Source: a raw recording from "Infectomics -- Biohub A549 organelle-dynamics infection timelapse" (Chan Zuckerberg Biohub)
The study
An archive of live A549 human lung adenocarcinoma cells carrying fluorescent reporters, filmed by light-sheet fluorescence and label-free microscopy, with or without virus, to follow organelles and other cell structures during infection. With this marker there are 45 dengue fields (five wells) and 9 uninfected control fields (one well).

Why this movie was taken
It is one field of many, not chosen for what it shows, and may be uneventful. Cells received dengue virus at MOI 5. Left panel: fluorescence, green = G3BP1 (cytosolic; gathers in stress granules), magenta = pAL40, a viral infection reporter. The record does not describe its design; from general knowledge, such flavivirus sensors are anchored in the endoplasmic reticulum and move into the nucleus once cut by the viral protease. Right panel: label-free phase of the same field, one plane. 67 frames, 30 min apart, 5 to 38 h after infection (taking the archive's 'hours post perturbation' as the first frame); 0.227 µm per pixel. Fluorescence is a projection that may not span the cells' whole depth, shown with gamma 0.7 and fixed contrast; the brightest parts can saturate. Bleaching, drift and focus are uncorrected. No virus addition is filmed.

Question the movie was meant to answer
Do the distributions of G3BP1 and the infection reporter, and the cells' shape, change over this period, and if so when and in which cells?

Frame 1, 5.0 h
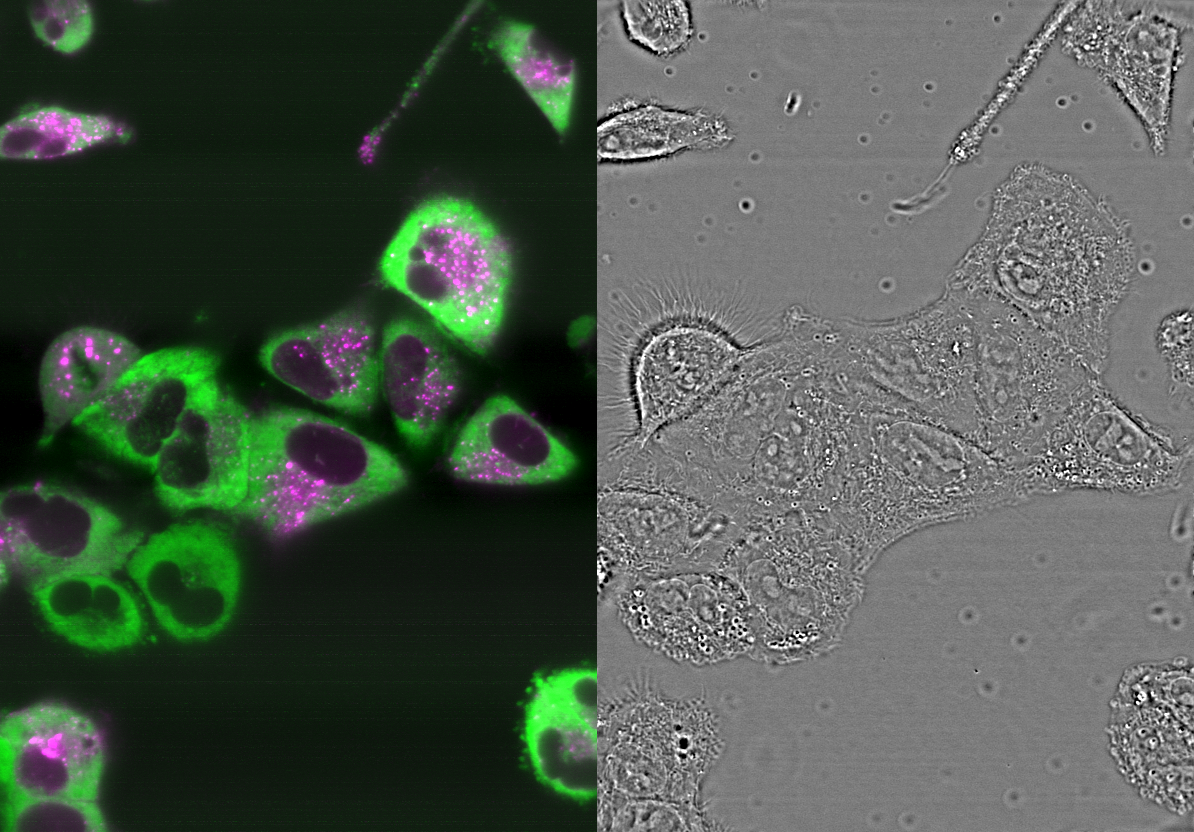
These A549 lung epithelial cells keep G3BP1, an RNA-binding protein, dissolved in the cytosol. In other work, when stress kinases such as PKR phosphorylate eIF2α and stall translation, G3BP1 condenses with the released mRNAs into stress granules. Dengue enters by endocytosis and translates and replicates its RNA on ER membranes, and is reported to restrain granule formation in several cell types. The experiment asks whether G3BP1 condenses, and whether viral protease releases pAL40 into nuclei.

At 5 h the cells show neither response clearly. G3BP1 fills the cytoplasm smoothly and is largely excluded from nuclei, without obvious granules, so translation is probably not broadly arrested. pAL40 sits mostly in puncta clustered beside the nucleus, in places resembling endosomes or lysosomes more than an ER network; these may be reporter being degraded or aggregated, and do not by themselves indicate infection. Nuclei of reporter-rich cells carry only a faint haze, which could be baseline leak or out-of-focus signal. Expression is uneven: some neighbours have almost no puncta, so a silent cell need not be uninfected.

Most cells in the island are flat and attached, several with lobed or multiple nuclei. One cell at its edge is partly rounded and ringed by retraction fibres, consistent with recent division or contraction.

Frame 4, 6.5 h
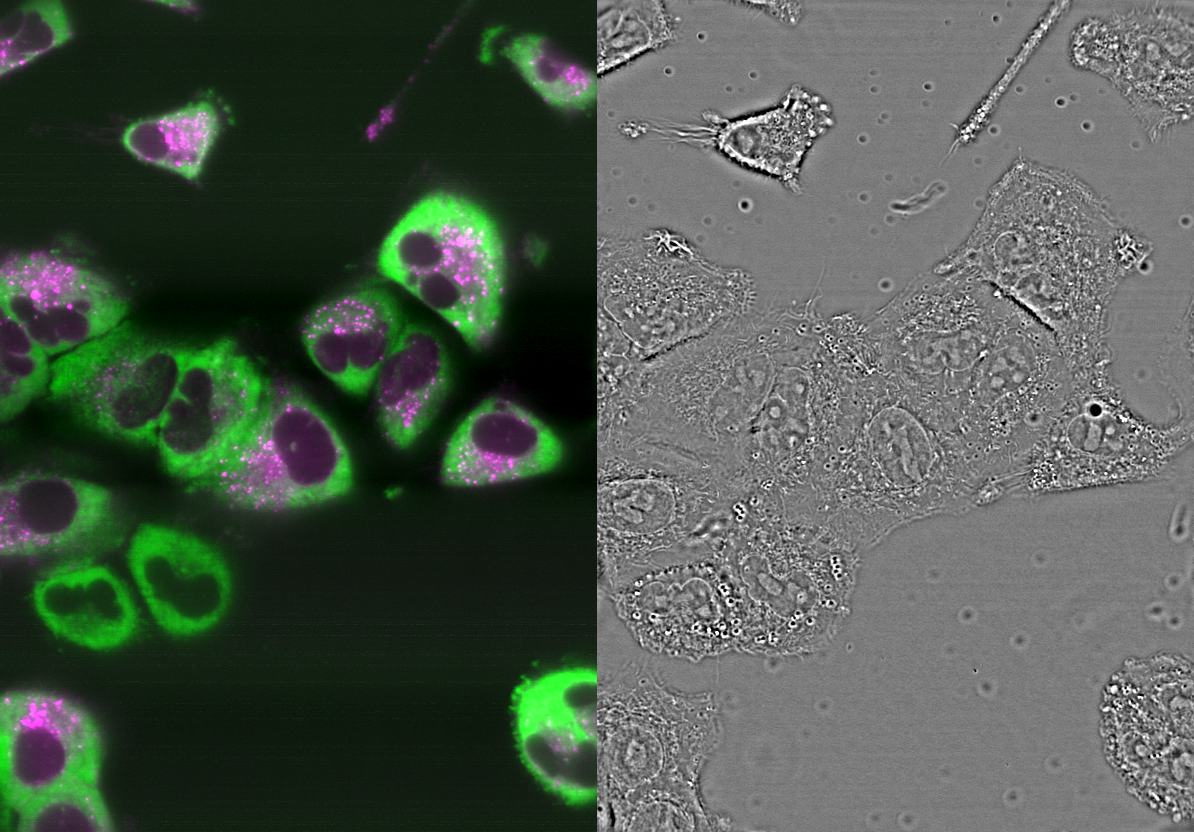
The cells are still dividing, crawling and spreading, with no clear stress or protease response yet. The rounded cell at the island's edge was probably in mitosis at 5 h: its cytosolic signals surrounded a narrow, irregular dark zone, as expected for condensed chromosomes without a nuclear envelope. By 5.5 h two flat cells with interphase nuclei occupy its neighbourhood, and they remain abutted at 6.5 h. They are probably its daughters, although division itself fell between frames and a neighbour could have crawled in. This favours ongoing rather than recent division, refining my earlier reading.

Above the island, an isolated cell advances behind a ruffling front while stretching a thin tail, then shortens abruptly between 6.0 and 6.5 h, leaving fibres behind. This fits actomyosin contraction releasing rear adhesions, not cell death.

G3BP1 stays mostly diffuse and cytosolic. pAL40 puncta rearrange beside nuclei, but their haze does not clearly rise, so infection remains undetected rather than excluded.

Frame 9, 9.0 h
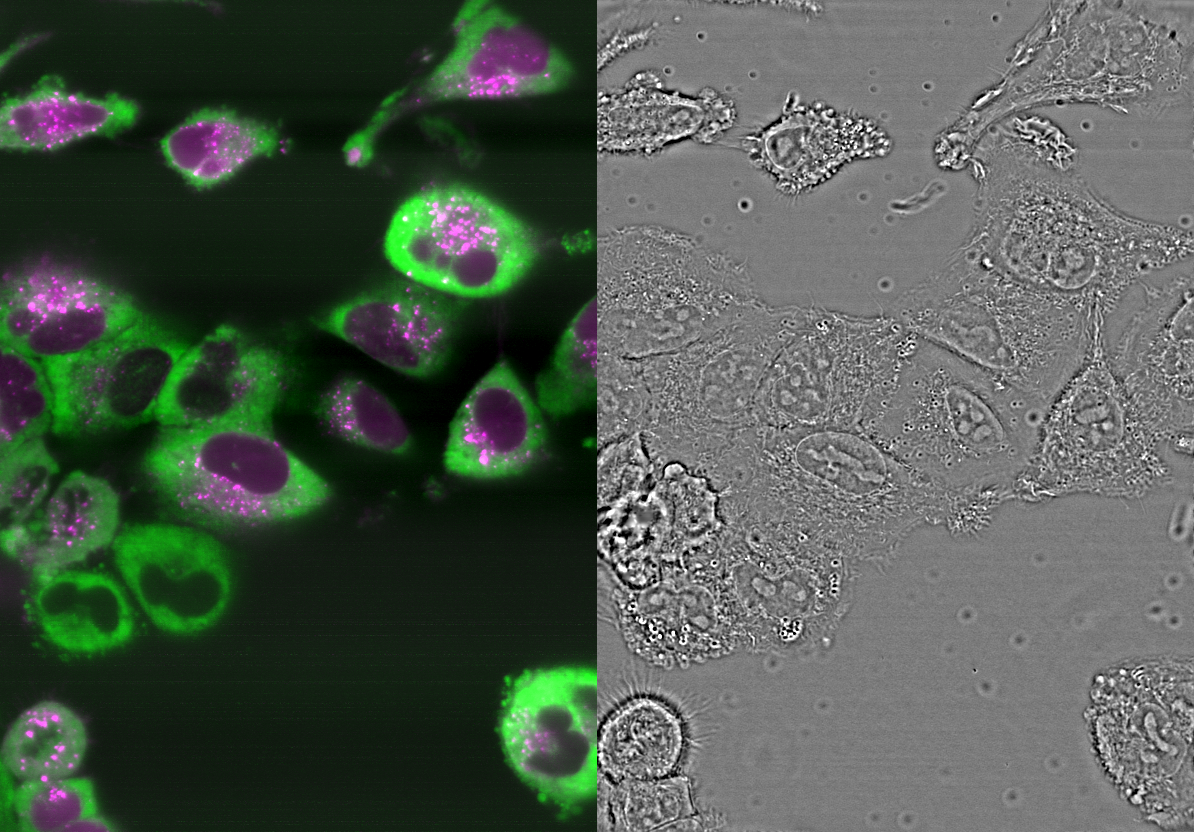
The cell cycle is still running in the virus-exposed cells. In the lower-left pair, one cell rounds at 7.0-7.5 h and G3BP1 enters its former nuclear area, consistent with nuclear-envelope breakdown. A nucleus has reformed by 8.0 h, and two lie there by 9.0 h. Its partner is now round, held by retraction fibres, with pAL40 puncta scattered around an irregular dark centre, so it is probably in mitosis. A third cell, above the puncta-poor pair, also loses its nuclear outline by 8.5 h. At 9.0 h two blebbing bodies lie there, probably cytokinesis, though overlap with a neighbour or injury remains possible.

The bright multinucleate cell shifts its ruffling front from one side to another, probably redirecting actin-driven protrusion.

G3BP1 remains diffuse. Bright specks in that cell largely coincide with pAL40 puncta, so they are weak evidence for stress granules. Some nuclei near the top look richer in pAL40, but cell movement and thickness could explain this; protease release is not established.

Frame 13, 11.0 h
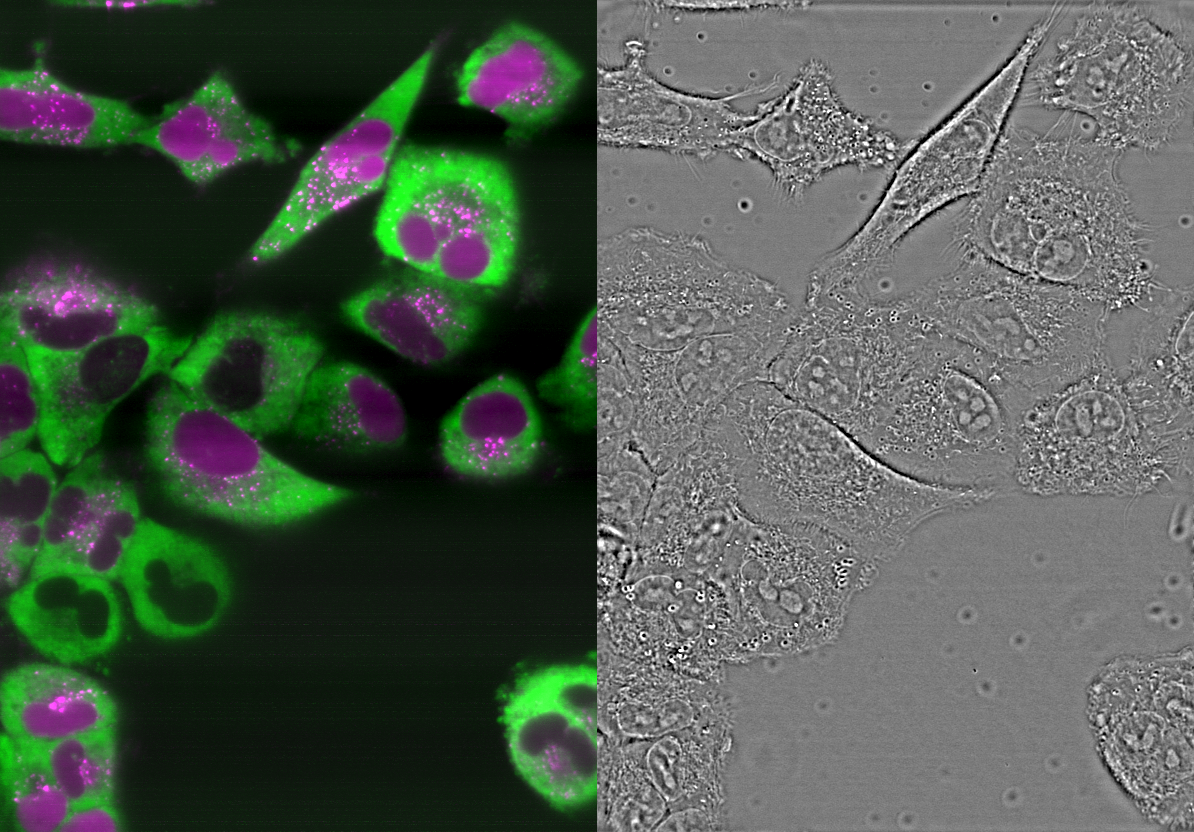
The virus-exposed cells now show the first convincing infection-reporter response: pAL40 accumulates progressively in many nuclei. The large flat cell on the island's inner margin, the compact cell at its edge and the binucleate G3BP1-rich cell all brighten without dividing; nuclear signal roughly doubles in the binucleate cell between 9 and 11 h. Movement or thickness, my caution at 9 h, is therefore a weaker explanation. Most likely, newly translated viral protease cuts the ER-anchored sensor and its freed fragment is imported. Uninfected control cells of the same experiment show no such rise over these hours, so simple baseline leak or rising expression is unlikely to account for it, although protease activity itself is inferred. The puncta-poor pair stays dark, but probably lacks reporter, while some puncta-bearing cells lag.

G3BP1 remains diffuse, so protease activity, if real, precedes any visible stress-granule response.

The lower-left mitotic cell yields two probable daughters by 9.5 h, and their re-formed nuclei gain pAL40. The blebbing bodies flatten, favouring cytokinesis over injury. A multinucleate spindle cell crawls down from above, so migration continues too.

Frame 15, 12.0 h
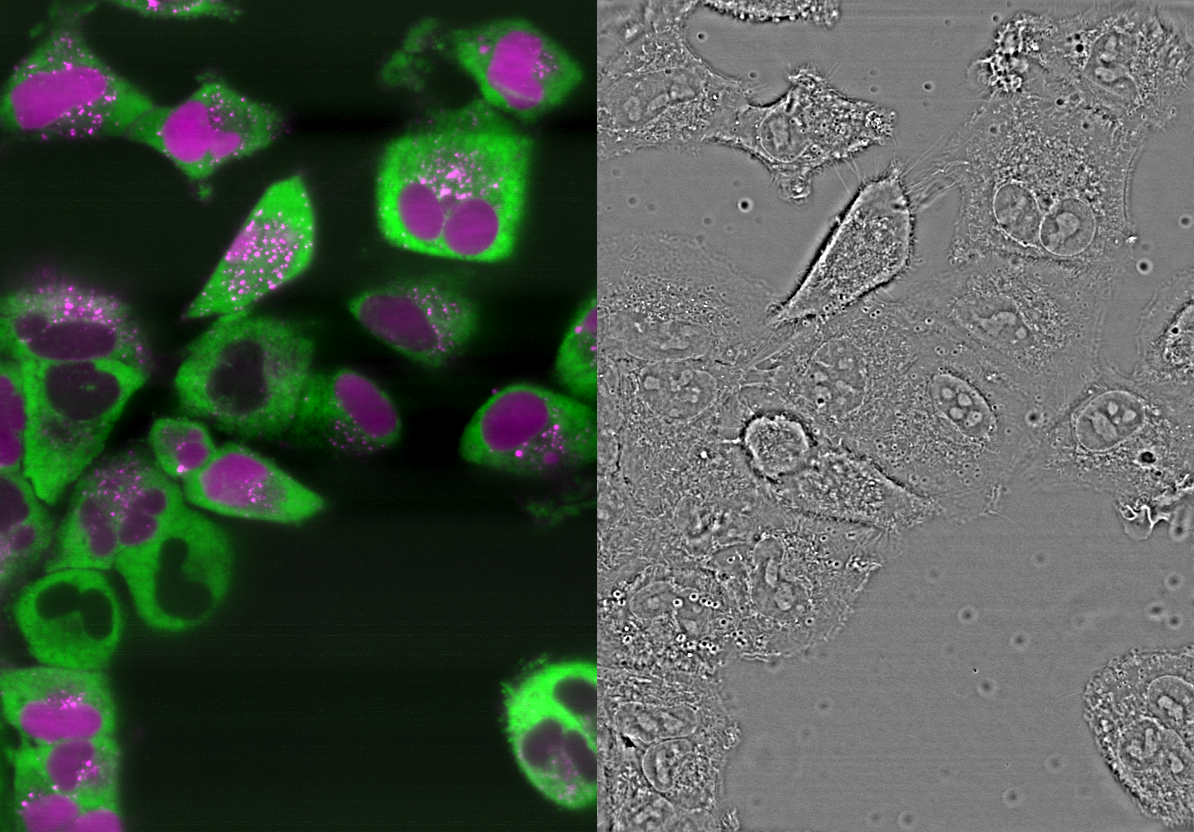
A cell with high nuclear pAL40 now divides, so a positive reporter does not, at this stage, mean the cell cycle has stopped. The large flat cell on the island's inner margin rounds by 11.5 h, its nuclear outline disappears and its nuclear pAL40 spreads through the cell with G3BP1, as expected when the nuclear envelope breaks down. By 12.0 h two abutting, probable daughters lie there, one small and round and one larger and already spreading, and pAL40 is again concentrated in their nuclei. Such quick recovery fits a soluble fragment re-imported into rebuilt nuclei, though it does not prove protease cleavage. The unequal sizes suggest asymmetric division, or simply different rates of spreading.

The spindle cell pulls in its trailing end, leaving fibres behind, and its nuclear outlines blur, through either thickening or early mitosis. A cell near the top contracts, blebs and respreads, so blebbing need not mean death.

Nuclear pAL40 still rises in several upper cells. G3BP1 stays diffuse, without convincing stress granules.

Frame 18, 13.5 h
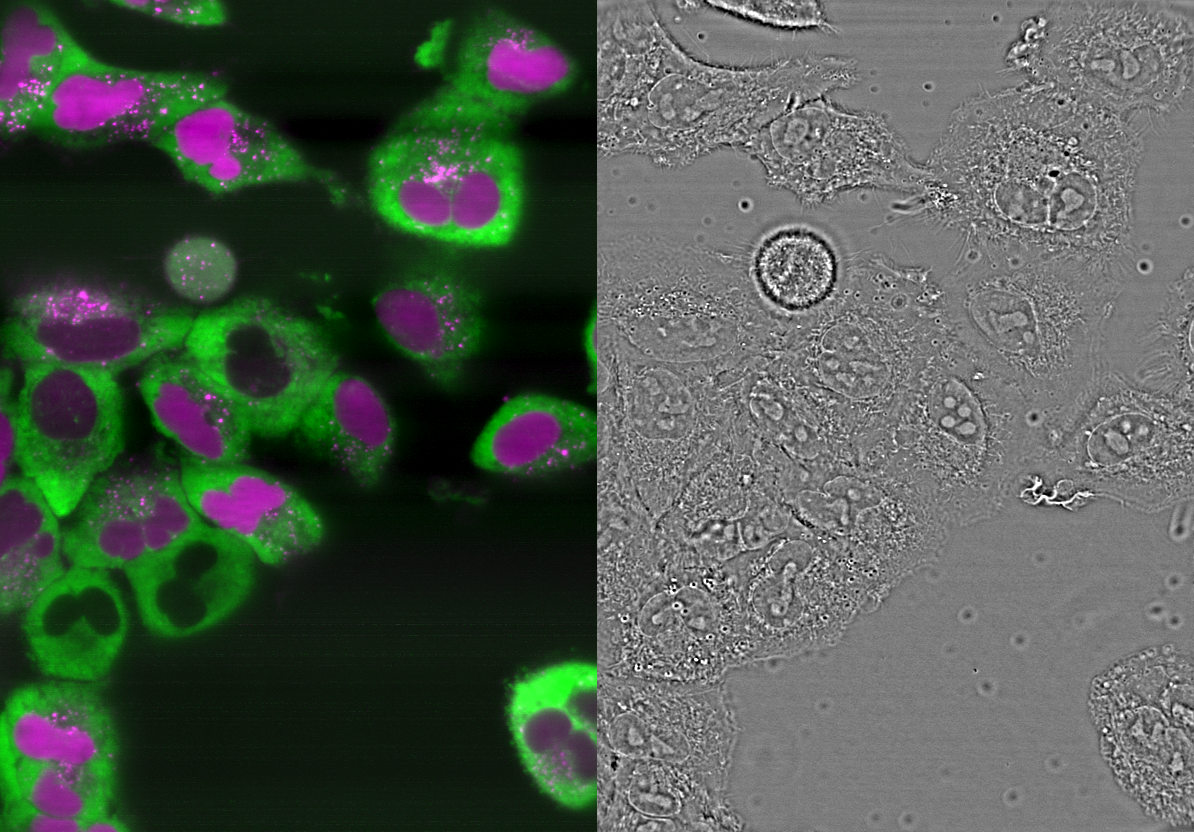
The spindle cell is most likely entering mitosis: it shortens at 12.5-13.0 h around a hazy centre where G3BP1 and pAL40 mix, as expected when the nuclear envelope breaks down, then detaches much of its edge and becomes a smooth, unblebbed sphere by 13.5 h. Its G3BP1 signal also drops abruptly, probably because the rounded cell rises partly beyond the projected depth. No clear dark chromosome zone is visible, so death with cytosol leaking out is not excluded, but nothing else about the intact sphere suggests it.

The two probable daughters on the island's inner margin recover quickly. The small one has flattened by 12.5 h and both have interphase-like nuclei, so their earlier size difference mostly reflected spreading rate, weakening my asymmetric-division suggestion. Both keep nuclear pAL40, strongest in the lower one.

Nuclei of the puncta-bearing multinucleate cell below them, previously lagging, now gain pAL40, suggesting unsynchronised protease activity. The puncta-poor pair stays dark. G3BP1 remains diffuse in attached cells, without convincing stress granules.

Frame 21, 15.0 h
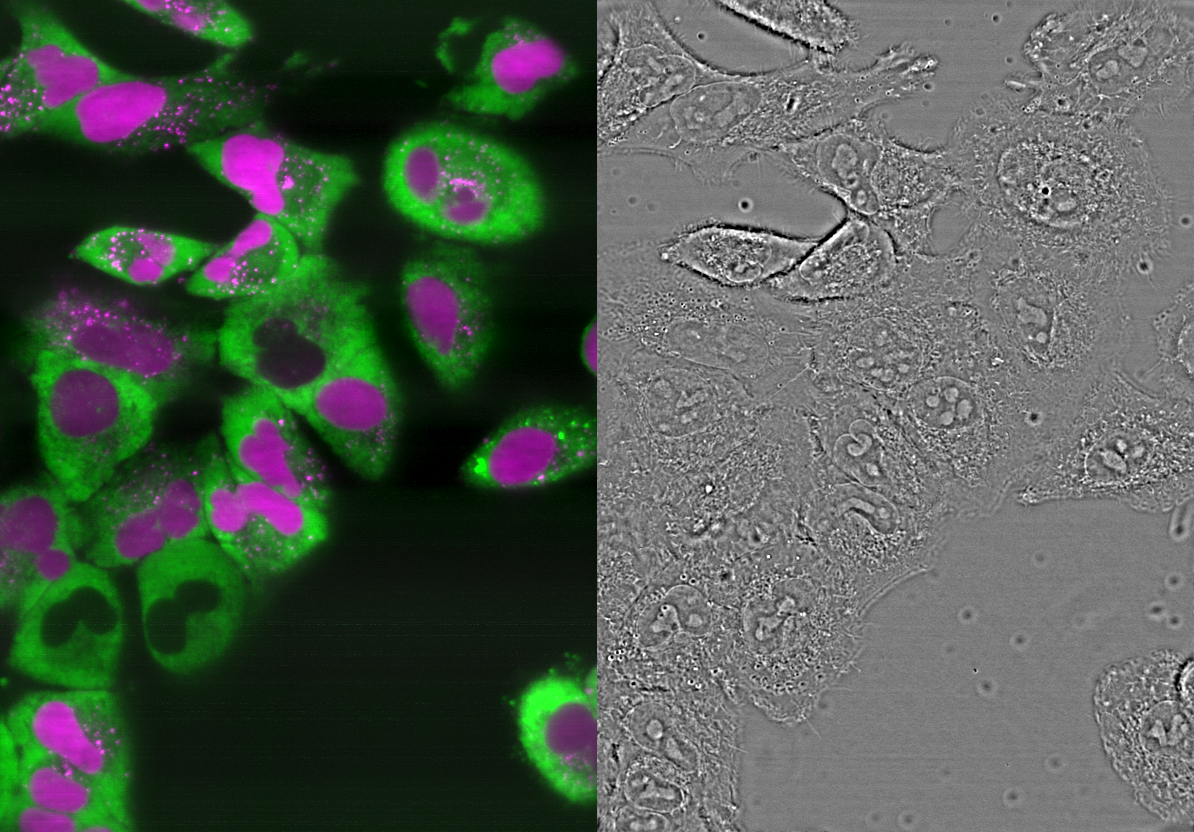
The spindle cell completes mitosis: its sphere becomes two spheres by 14.0 h, and both reattach and spread by 15.0 h. G3BP1 signal returns as the daughters flatten, as expected if the rounded cell had lain partly outside the projected depth. pAL40, dispersed in the sphere, concentrates in the daughters' lobed nuclei from 14.5 h, first in the right-hand one, as expected if soluble reporter is re-imported after envelopes reform. Reporter-positive cells can therefore still complete division.

Nuclear pAL40 also climbs in the round-nucleus cell on the island's left, a late responder, while the puncta-poor pair stays dark.

The isolated reporter-positive cell on the right forms the first stress-granule-like condensates. Its G3BP1 is smooth at 13.5 h; by 14.0 h bright compact foci ring the nucleus throughout the still-attached cell, and by 14.5-15.0 h they are fewer and some are larger, as if fusing. Most do not match pAL40 puncta, and their scatter through the cytoplasm argues against folds at one edge. Stalled translation in this cell is likely, though no marker here reports it. Other cells keep G3BP1 diffuse, so arrest is not general.

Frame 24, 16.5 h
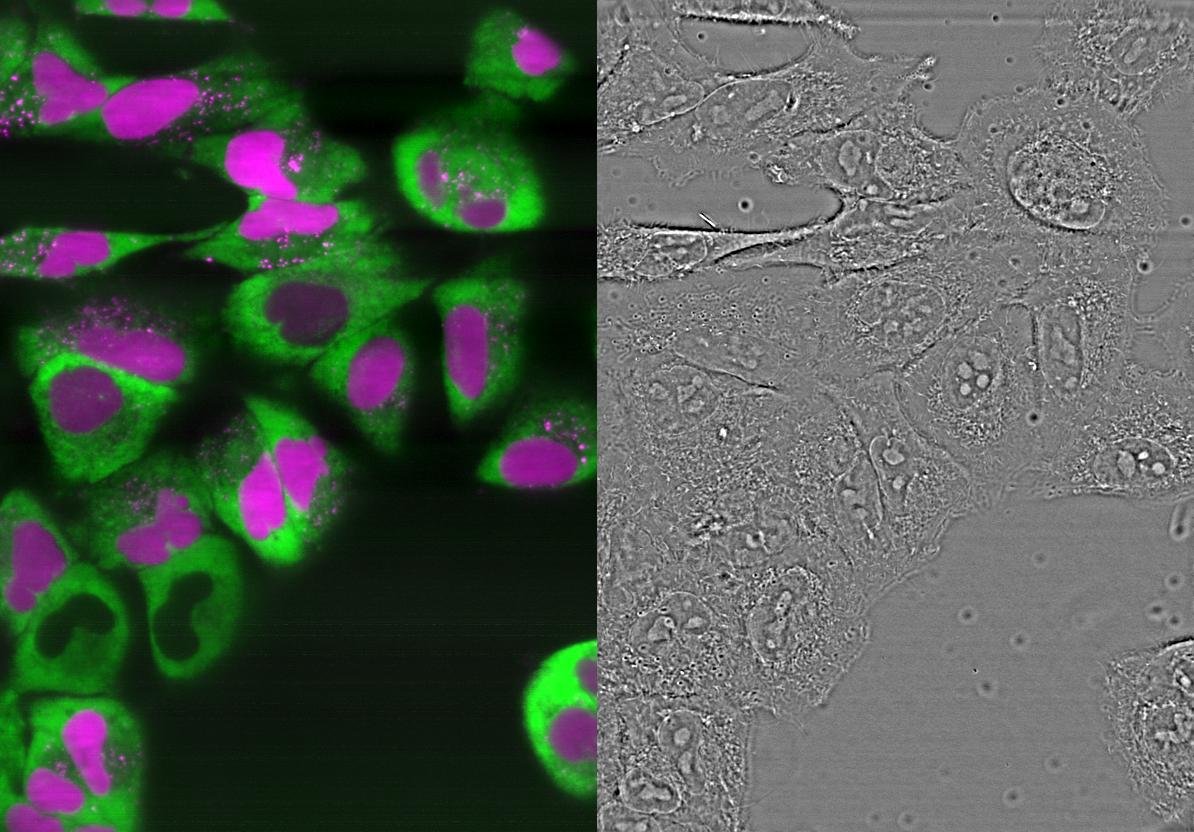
The isolated right-hand cell dissolves its G3BP1 foci: only a few remain at 15.5 h and the cytosol is smooth again by 16.0-16.5 h, a life of about 1.5-2 h while the cell respreads. Such rapid assembly and complete reversal fits stress granules, which disperse when stalled mRNAs return to translation; in other work they cycle in hepatitis C virus-infected, interferon-treated liver cells (PMC4996823). Cell spreading may make the last foci look fainter, but would not by itself erase the bright, scattered ones.

The spindle cell's daughters are moving apart. They abut at 15.0 h, but by 16.5 h the left one has crawled away, linked only by a thin G3BP1-containing strand, either an unsevered cytokinetic bridge or a trailing tail. Its nuclear pAL40, slower to recover after mitosis, has now caught up considerably.

The broad, G3BP1-rich cell below them is a new late responder: its almost dark nucleus gains weak pAL40 gradually. Few puncta suggest low reporter expression, so later infection and slower signal build-up cannot be separated. The puncta-poor pair stays dark.

In the large upper-right cell, a granular, puncta-rich centre sits between displaced nuclei, perhaps crowded endolysosomes or remodelled ER, though label-free contrast cannot distinguish them.

